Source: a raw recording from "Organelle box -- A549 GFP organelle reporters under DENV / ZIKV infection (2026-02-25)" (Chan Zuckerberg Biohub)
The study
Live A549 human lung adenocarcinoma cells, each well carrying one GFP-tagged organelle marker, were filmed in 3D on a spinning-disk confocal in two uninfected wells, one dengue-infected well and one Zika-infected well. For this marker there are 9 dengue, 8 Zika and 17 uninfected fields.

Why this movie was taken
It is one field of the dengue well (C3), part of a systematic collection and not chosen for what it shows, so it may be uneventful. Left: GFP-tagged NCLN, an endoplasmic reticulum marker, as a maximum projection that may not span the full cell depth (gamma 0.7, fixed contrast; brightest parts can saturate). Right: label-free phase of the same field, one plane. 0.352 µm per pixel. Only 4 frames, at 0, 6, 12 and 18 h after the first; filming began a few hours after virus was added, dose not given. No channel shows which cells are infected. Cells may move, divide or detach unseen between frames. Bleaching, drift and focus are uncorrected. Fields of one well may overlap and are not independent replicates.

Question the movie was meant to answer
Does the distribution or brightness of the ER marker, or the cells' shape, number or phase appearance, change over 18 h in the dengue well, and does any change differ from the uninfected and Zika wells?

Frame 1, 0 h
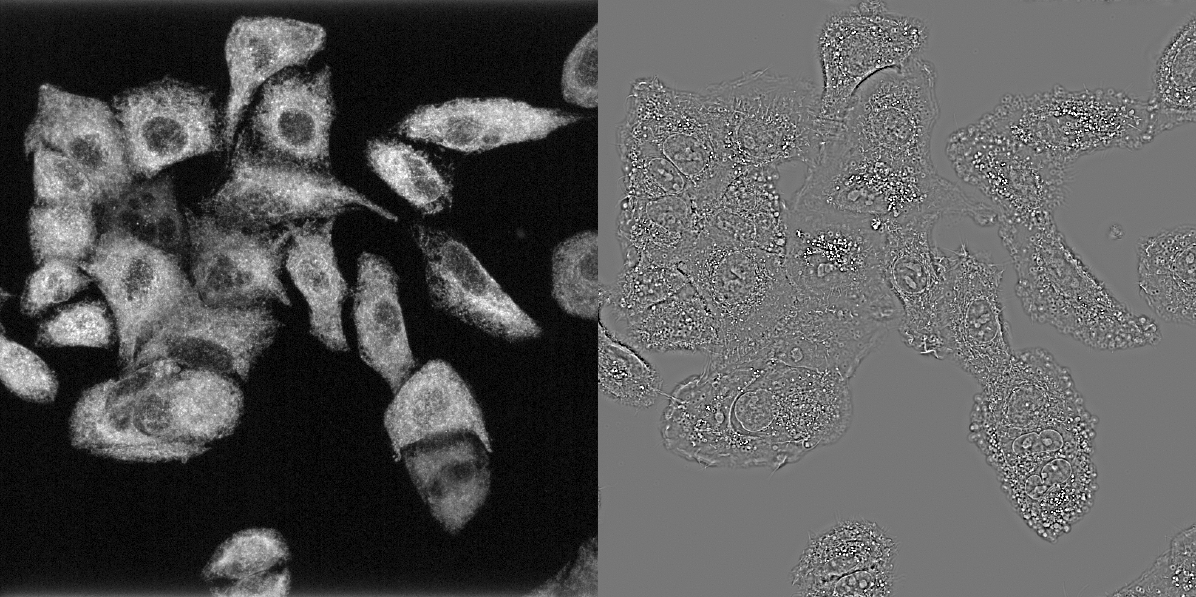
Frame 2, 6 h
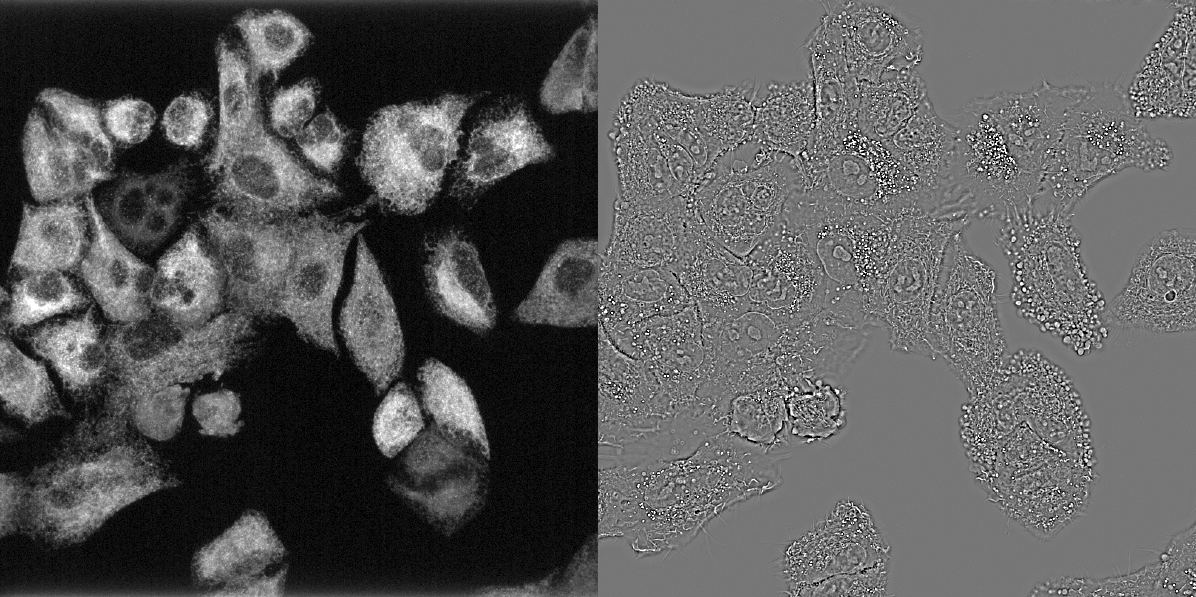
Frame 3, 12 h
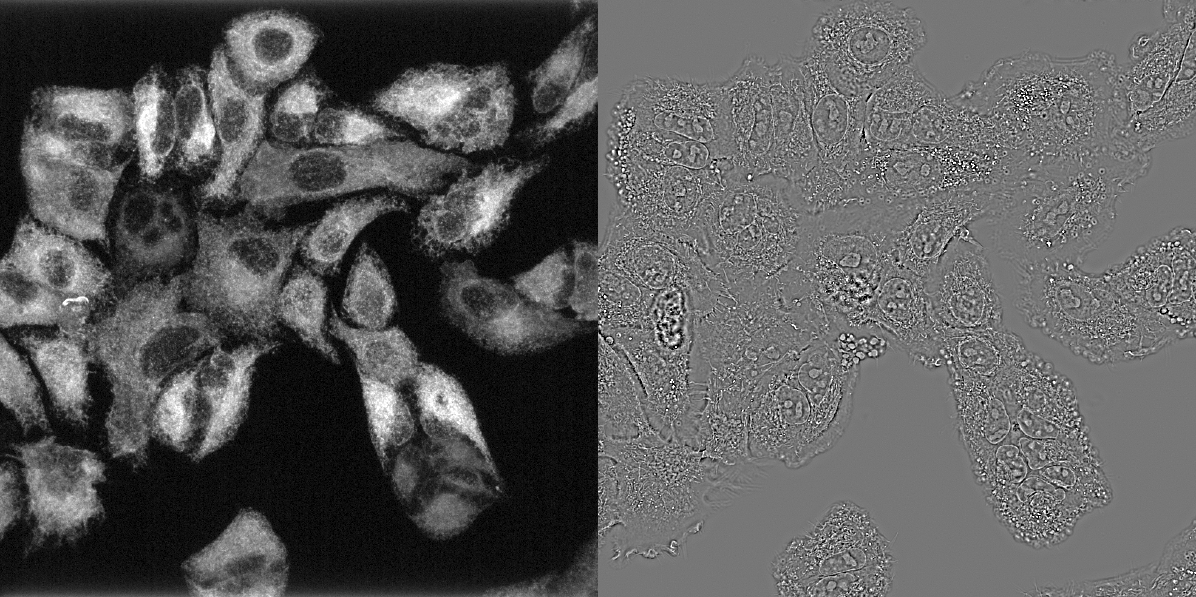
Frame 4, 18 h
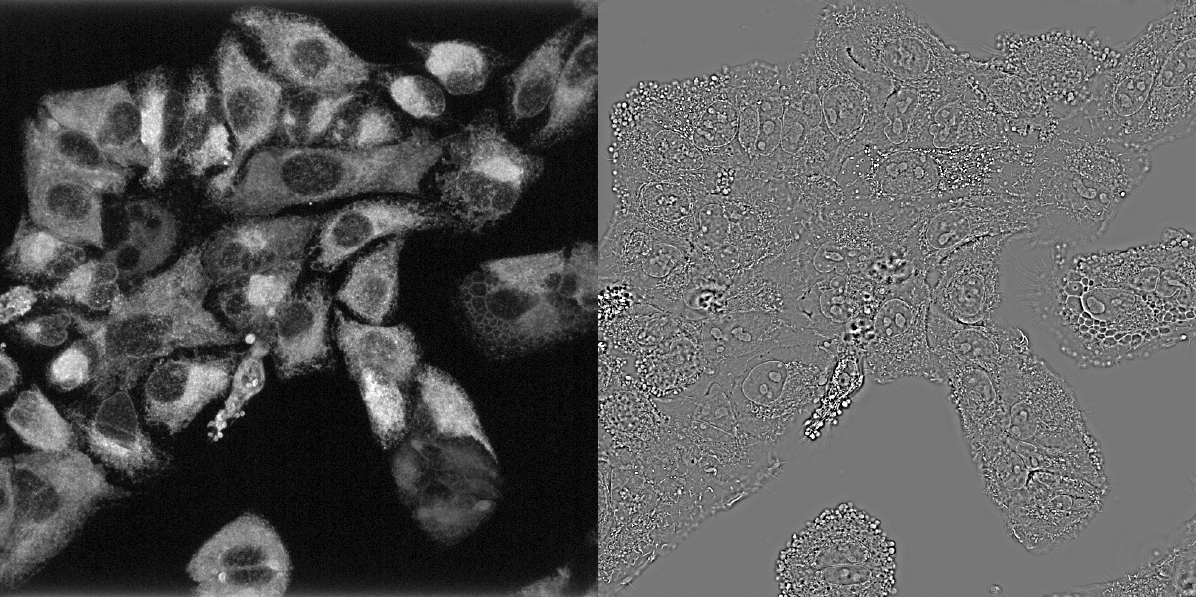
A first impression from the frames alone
Compact juxtanuclear NCLN masses multiply while the peripheral ER dims. Frames: sharply bounded NCLN-dense masses on one side of the nucleus rise from about 3 to 8, 12 and 21, and the remaining cytoplasm of several of these cells becomes thin and lacy. Earlier measurements: median marker falls about 30% while whole-field signal is nearly unchanged, which fits gathering of ER better than simple loss. The few infected fields measured have more masses than the uninfected ones. Established knowledge: flaviviruses concentrate ER in perinuclear replication compartments. Inference: dengue probably contributes, but compact cells are thicker, and a maximum projection turns thickness into brightness.

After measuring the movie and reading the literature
Dense ER clumps beside nuclei in virus wells
In all four virus-well fields examined (three dengue, one Zika), but in neither of two uninfected fields, dense clumps of endoplasmic reticulum beside the nucleus took up more of the cell area after 18 hours than at the start, which resembles the known flavivirus replication compartment although no virus was stained here.

What could not be tested comes first: no virus stain, no full stacks, no second ER marker and one well per virus. Which cells are infected, and what gathers the ER, are therefore inferences.

What is seen is clear. NCLN-labelled ER, initially spread through most cells, later sits in dense, sharply edged masses on one side of the nucleus, with thin lacy ER elsewhere; some nuclei look dented. At 18 h roughly 15 of about 40 cells carry one (unblinded). Segmentation finds 5, 7, 11 and 17 masses, with contrast rising from 2.0 to 3.1.

Cell area above twice the local median rises from 0 to 18 h in 4 of 4 infected fields (ending at 2.9-6.1%) but in neither of 2 uninfected fields to any comparable extent (0.7-0.9%). The 18 h separation survives three other mask settings, and cell density does not explain it. The rise is not steady: DENV_8 drops from 15 masses to 7, ZIKV_3 from 21 to 19, and under the strictest mask the 12-18 h increase disappears.

Two supporting arguments of the first reader need correction. Flat whole-field signal does not show redistribution, because cell-covered area grew from 43% to 54%. In seven mass-bearing cells followed by position, contrast rose from 6 to 18 h in 5 and fell in 2; surroundings dimmed in 6; the mass itself brightened to 12 h in all 7 but stayed above its 6 h value in only 3. Bleaching may add to the dimming, as uninfected medians fall 5-10%.

Could projection have produced it? A maximum projection takes the brightest voxel, so thickness alone should not make sharp masses, but thin periphery may look too dim. Four of 12 chosen uninfected compact cells reach contrast 2.1-2.9, and brightness-matched contrast overlaps for DENV_8. Thickness may contribute; it does not explain a rise confined to infected fields.

The best explanation is the flavivirus main replication compartment. In the nearest paper opened, Zika packs most ER into one compartment beside a bean-shaped nucleus, and dengue-2 does so more slowly (PMC8699624). Live imaging shows such clusters converging (PMC10754076), perinuclear ER signal rises in dengue-infected cells (PMC9640912), and A549 cells form one-sided clusters with West Nile and Zika viruses by an aggresome-like route (PMC13288479). The phenomenon is known. Only NCLN as the label was not found in print, most simply as a passive ER reporter. The record holds no analysis.

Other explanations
1. Compact or thick cells plus projection: about 12% as main cause. A maximum projection reports the brightest voxel, not summed depth, but a thin periphery underfills a voxel and could look dim. Compact uninfected cells reach contrast 2.1-2.9 in 4 of 12 chosen (5 of 7 chosen main-movie cells reach at least 2.2 at 18 h), and excluding background did not remove this. Brightest-region medians at 18 h: DENV 2.10, 1.63, 1.95; ZIKV 1.83; uninfected 1.46, 1.70. So thickness may contribute, but does not explain the rise in infected fields alone.
2. Aggresome-like response at the microtubule-organising centre: a possible mechanism rather than an exclusive rival; ER-containing in A549 with WNV or ZIKV (PMC13288479). Untested here.
3. Dying or rounding cells: about 3%. Fits the beaded remnants, but most mass-bearing cells remain attached with nuclear outlines.
4. Bleaching, focus, saturation: about 2% for the masses, though bleaching can add to the peripheral dimming.
5. Non-viral difference between wells: about 3%; cannot be excluded with one well per virus.

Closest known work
PMC8699624 (opened, selected passages) is the nearest: ZIKV condenses most ER into one compartment beside the nucleus (23% of infected cells at 12 h, 79% at 24 h), with a bean-shaped nucleus; DENV-2 forms similar ones, more slowly. Differs: SNB19 astrocytoma, KDEL/calnexin markers, virus stained.
PMC10754076 (opened, selected passages): about 50% of ER concentrated in perinuclear main replication compartments, rising from 16 h; live SIM in ZIKV-infected HeLa; DENV said to be similar.
PMC13288479 (opened, selected passages): one-sided ER-containing clusters in A549 with WNV/ZIKV, aggresome mechanism.
PMC11915877 (opened, selected passages): JEV NS1 concentrates perinuclear ER; JEV does so in several cell types including A549.
PMC9640912 (opened, selected passages): perinuclear ER signal rises over 20 h in live DENV-infected U2OS cells, not in mock.
PMC7708840 (abstract only): ZIKV dense central ER matrices. PMC6521869 (abstract only): EMC colocalises with the DENV replication organelle.
Left as new: only NCLN as the label, in live dengue-well A549 cells; no paper on NCLN in flavivirus infection was found.

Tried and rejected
Loose detector: marked ordinary perinuclear ER, 8-18 hits per uninfected frame. Whole-field CV and p95/p50 did not separate wells: 18 h p95/p50 is 1.93-2.52 infected against 1.91-2.21 uninfected. 'Flat total means redistribution': rejected, cell area changed. My earlier claim that high contrast in uninfected compact cells came from background in the disc: rejected, 4 of 12 stay at 2.1-2.9 after exclusion. A lasting rise in mass brightness: not supported (3 of 7 above 6 h value at 18 h). The strictest mask weakens the late trend (DENV_1 1.63 to 0.62%; DENV_8 0.60 to 0.52%; DENV_7 0.66 to 0.65%; ZIKV_3 1.29 to 0.36%, 12 to 18 h). Nuclear denting was not counted in any field; tracked cells were selected, not random.

